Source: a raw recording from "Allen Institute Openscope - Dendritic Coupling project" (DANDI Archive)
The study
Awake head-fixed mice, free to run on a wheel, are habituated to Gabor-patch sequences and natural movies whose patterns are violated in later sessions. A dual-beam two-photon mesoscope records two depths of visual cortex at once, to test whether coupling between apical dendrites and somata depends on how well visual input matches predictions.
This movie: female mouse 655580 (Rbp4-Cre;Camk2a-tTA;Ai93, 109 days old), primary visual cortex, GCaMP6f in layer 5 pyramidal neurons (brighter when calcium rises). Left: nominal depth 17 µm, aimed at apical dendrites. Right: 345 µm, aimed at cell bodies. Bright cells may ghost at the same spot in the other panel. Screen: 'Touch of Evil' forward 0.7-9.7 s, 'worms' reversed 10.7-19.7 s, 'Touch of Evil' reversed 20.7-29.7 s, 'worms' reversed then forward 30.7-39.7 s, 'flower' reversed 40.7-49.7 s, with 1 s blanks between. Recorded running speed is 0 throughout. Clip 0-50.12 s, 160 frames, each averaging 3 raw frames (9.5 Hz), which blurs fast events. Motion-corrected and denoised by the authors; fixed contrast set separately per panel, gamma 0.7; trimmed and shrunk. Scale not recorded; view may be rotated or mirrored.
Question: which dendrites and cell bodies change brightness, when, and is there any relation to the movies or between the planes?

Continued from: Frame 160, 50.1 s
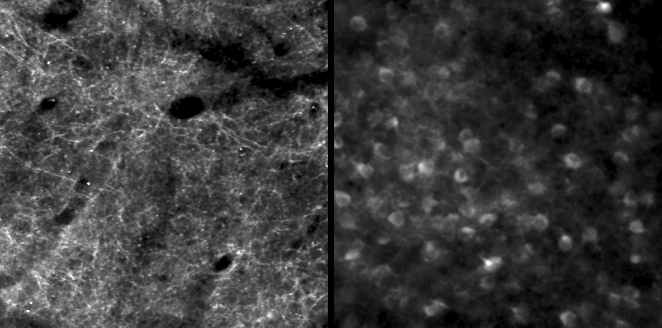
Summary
Layer 5 pyramidal neurons collect mostly local and feedforward input near the soma and much feedback in the layer 1 tuft. In other work, back-propagating spikes and dendritic calcium spikes link the two. Here GCaMP6f reported sparse somatic bursts, usually in one or a few neurons at a time, each clearing over roughly half a second to two seconds. Two bright somata were already clearing calcium at 0 s. Group events raised calcium in tuft segments and about six to ten scattered somata at about 2.2, 6.3, 13.9, 18.6, 25-26, 33.4-35.6 and 38.5 s, suggesting regenerative dendritic events during shared recruitment. Between them, activity passed from cell to cell. A neuron right of and below centre stayed bright from 34.4 to about 36 s, probably firing repeatedly, before the quiet spell around 37.2 s. "Flower" brought especially sparse activity, ending with a lower-middle burst at 49.2-49.5 s that was still clearing at 50.1 s.

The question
The movie answers this partly. Scattered somata and forked, curved or beaded tuft segments changed during clips and blanks alike, and no onset, offset or reversal produced a broad response. There is a relation to the movies in the somata: 11 of 28 somatic events in the first "Touch of Evil" clip recurred about 20 s later in the same cell, against about one on average and at most five at other delays. Examples are the cells at 2.2 and 22.1 s, 6.3 and 26.2 s, and 8.8 and 29.0 s. The shared opening of the two "worms" clips gave a weaker repeat (12.6 and 32.8 s, 13.9 and 33.4 s). Tuft branches showed no such timing overall. The planes were related in total activity (correlation 0.73, at most 0.20 after shifting one in time), beyond chance. Pairing of individual cells is not shown: the best candidate, a right-of-centre soma and a curved tuft branch, rose together twice, at 35.0 and 38.5-38.8 s. Many bursts lacked a partner, as at 12.6 s.

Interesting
First, the "Touch of Evil" repeat kept its order although the second clip is listed as reversed. Neurons tied to scenes should have fired in reverse order. They may follow time since onset or features shared by both directions, or the listed direction may be wrong. I am fairly sure of the repeat, not of its cause. Stimulus frames aligned to many repeats in each direction would test this.

Second, a forked tuft branch lit at 6.3 s, at 24.3 s, close to when reversal would bring that scene back, and weakly at 41.0 s in "flower". Scene-following is possible, but three events cannot establish it. More presentations would.

Third, unmatched tuft and somatic events are common. In labelled single neurons of this area, tuft transients occur about 60% as often as somatic ones and branch-restricted ones are rare (PMC6974354). Bursts such as those at 15.8 and 34.4 s may therefore have failed to invade the tuft, while a partner outside the imaged slices is at least as likely. Tracing trunks in a volume stack would decide.

Fourth, the upper-edge soma stayed much brighter than its neighbours from 0 to 50.1 s, with one modest rise at 35.3 s. Heavy or nuclear indicator filling is more likely than constant firing, though unproven. A calcium-insensitive reference and targeted electrical recording would separate these.

